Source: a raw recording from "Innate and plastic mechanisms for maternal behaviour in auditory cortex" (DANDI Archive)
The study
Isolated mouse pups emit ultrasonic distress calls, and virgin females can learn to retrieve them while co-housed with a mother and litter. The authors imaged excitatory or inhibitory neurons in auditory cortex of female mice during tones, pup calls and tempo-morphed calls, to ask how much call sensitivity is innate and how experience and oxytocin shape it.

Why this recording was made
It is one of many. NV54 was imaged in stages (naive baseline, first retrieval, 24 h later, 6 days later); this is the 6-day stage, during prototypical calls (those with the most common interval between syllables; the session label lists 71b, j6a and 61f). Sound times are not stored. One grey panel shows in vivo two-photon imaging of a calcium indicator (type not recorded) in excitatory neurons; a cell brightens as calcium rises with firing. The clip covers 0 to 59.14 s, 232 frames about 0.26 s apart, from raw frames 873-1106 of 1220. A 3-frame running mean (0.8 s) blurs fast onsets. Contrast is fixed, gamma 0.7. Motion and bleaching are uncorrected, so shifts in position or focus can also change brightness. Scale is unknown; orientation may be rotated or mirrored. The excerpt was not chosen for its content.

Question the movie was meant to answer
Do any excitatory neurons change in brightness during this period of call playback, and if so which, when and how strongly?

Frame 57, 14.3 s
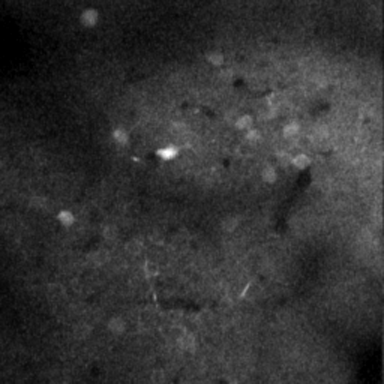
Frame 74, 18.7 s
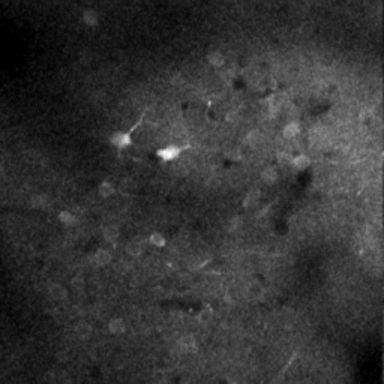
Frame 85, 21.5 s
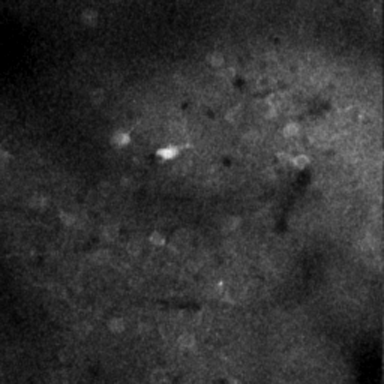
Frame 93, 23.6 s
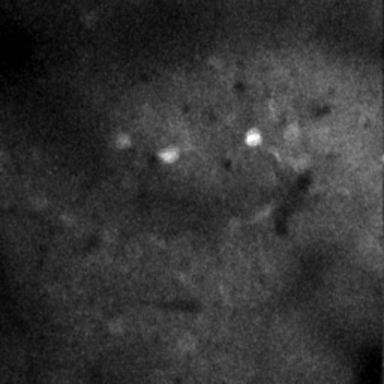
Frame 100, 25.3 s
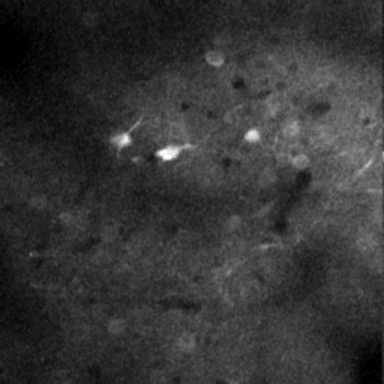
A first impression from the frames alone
A neurite segment repeatedly brightens before the nearby soma, then fails to join the soma's last rise. Seen: the segment is bright at 13.3 s while the first neighbour soma is still faint, and the soma is up by 14.1-14.3 s. The segment is faintly present at 25.3 s before the soma's rise near 27 s, and bright at 45.6 s before the soma brightens at 46.3-46.9 s. A faint line links them at 47.1 s. At 50.9 s the segment is still visible after the soma has faded, and at 59.1 s the soma fires with no clear segment signal. Known: back-propagating spikes raise dendrite and soma almost together, whereas local dendritic spikes or strong clustered input can load a branch first. Inference: this may be a dendrite that is active before, and sometimes independently of, its soma. It may instead be another cell's axon or dendrite, possibly presynaptic. The long oblique process of the lower left neuron passes close by at 45.6 s and is one alternative owner. A lead of about a second is long for simple dendrite-to-soma drive.

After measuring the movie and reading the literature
Active neurite probably belongs to another, hidden neuron
In a mouse's auditory cortex, a short nerve-fibre segment lit up before a nearby cell in 3 of 3 events (clearly in 2) yet stayed dark at 2 of that cell's 5 events, and it more likely belongs to a third, out-of-focus neuron, although no test here can settle who owns it.

Whose neurite this is cannot be tested here: there is no z-stack, no filled cell and no unaveraged frames. What follows on ownership is inference.

The events are real. A short segment beside a dark patch brightens three times in 59 s, far above its noise, without following frame shift or the dark patch. The 'first neighbour soma' is two overlapping bodies with nearly unrelated traces (r = 0.26). The lower-right one carries an oblique dendrite; the upper-left one is the segment's closest match. The segment precedes the upper-left body in 3 of 3 of its events, by 1.03, 0.34 and 0.54 s at half-rise, but only two are clean, since the second starts together with the lower-right body. Over the movie the best lag is one frame, also after deconvolution. Running averages cannot create the longer leads or an absence.

The segment misses 2 of the upper-left body's 5 events, including its brightest, at 59 s. Both missed events are cut by the clip, which weakens them. A dim leftward extension brightens with the segment and not with the upper-left body. It is direction-specific on a ring control and survives removal of any one event. This shows that a process longer than the bright segment behaves independently of the body. It does not show whose process it is: the extension climbs toward the body's lower edge, and an independently active dendrite of that body would look the same.

In two of two same-mouse movies a candidate segment lies within 2-4 pixels of the expected place. In the earlier session it fires once, with the same extension and nothing at either body. In the 24-h session it is weak, with slight signal near the bodies that goes against my reading. Imaging depth differs, so these are weak tests.

I favour a third, mostly out-of-focus neuron (about 0.60), because a process this close to its soma should normally light up when the soma fires strongly. Co-activity with the upper-left body is higher than any circular shift gives, but rests on three events; shared drive is a guess, and no sound rhythm was detected. A branch-first dendrite of that body keeps about 0.10.

In traced neurons, most dendritic transients coincide with global ones and rare independent ones are already shown (PMC6821494). In layer 5, about 40% of somatic events fade toward the tuft and branch-specific events are under 3% (PMC6974354). Nothing new is established. The source paper's text could not be read.

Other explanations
1. UL dendrite with local or branch-first activity, or one whose signal is lost at some soma events. For: 3 of 3 segment events near UL rises, leading by 0.34-1.03 s at half-rise; extension toward UL's lower edge; pair correlation beyond circular shifts. Against: silent at 2 of 5 UL events so close to the soma; published independent events are rare. About 0.15 (0.10 for the strong novel form).
2. Presynaptic axon or a cell driving UL. For: it leads. Against: fails at 2 of 5 UL events; no connectivity test. About 0.07.
3. LR dendrite. For: simultaneous step at 24.83 s; weak signal near LR's place in 15981105. Against: at most a trace at 18.5 s; r = 0.20. About 0.05.
4. Process of the lower-left neuron. For: it rises at 44.3 s and its long process passes nearby. Against: r = 0.29, no segment response at 2-5 or 9 s, and its process is seen as a separate line. About 0.03.
5. Spindle cell: r = -0.12. About 0.02.
6. Motion, focus or bleed-through. Against: shift r no more than 0.25; ring control shows direction-specific, not halo-like, spread. For: shape distorts at frames 186-188. About 0.04.
7. Indicator kinetics alone in a thin process: could give the one-frame lag, not the absences. About 0.04.

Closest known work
Nearest: PMC6821494 (Kerlin 2019, passages opened). Same: dendrite and soma calcium compared in vivo; most dendritic transients coincide with global events, with rare independent or persistent branch activity shown. Differs: motor cortex, traced dendrites, 15 Hz, motion-corrected; ownership is known there and not here.
PMC6974354 (Francioni 2019, passages opened): almost all tuft events are seen in the soma, about 40% of somatic events attenuate toward the tuft, branch-specific events under 3%. Differs: layer 5 V1, known anatomy, distal tuft, while this segment lies close to the soma.
PMC9233502 (opening of abstract only): L2/3 tuft and basal dendrites in mouse auditory cortex; about learning.
PMC8979587 (opening of abstract only): back-propagating spikes fail to load calcium into some L2/3 branches; could explain absent signals, not the lead.
PMC8815790 (opening of abstract only): unmixing of neighbouring cells' traces.
Left as new: nothing established; a branch-first dendrite here would be one unproven instance of a known kind.

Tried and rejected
Drift, duplicate frames, dark patch and focus. Ownership by lower-left or spindle cell. AR(1) deconvolution at tau 0.8, 1.5 and 2.5 s: lag maximum stays at one frame, so the longer lead is largely a slow ramp in the segment; this goes against a robust one-second lead. Sound-locking: UL onset spacings look like multiples of about 6.5 s, but 52 population onsets show no periodicity there (vector length 0.05) and no period beyond shuffles (0.28 vs 95% null 0.36), so shared sound drive is unsupported. Correlation as proof of ownership: 27 of 1,026 region pairs here and 3 to 73 pairs in four other movies also reach r = 0.74; 10 of 1,026 reach 0.86 (pairs may include parts of one cell). Extension as proof of a third neuron: it fails to discriminate, see above. Raw frames outside the clip are not available.

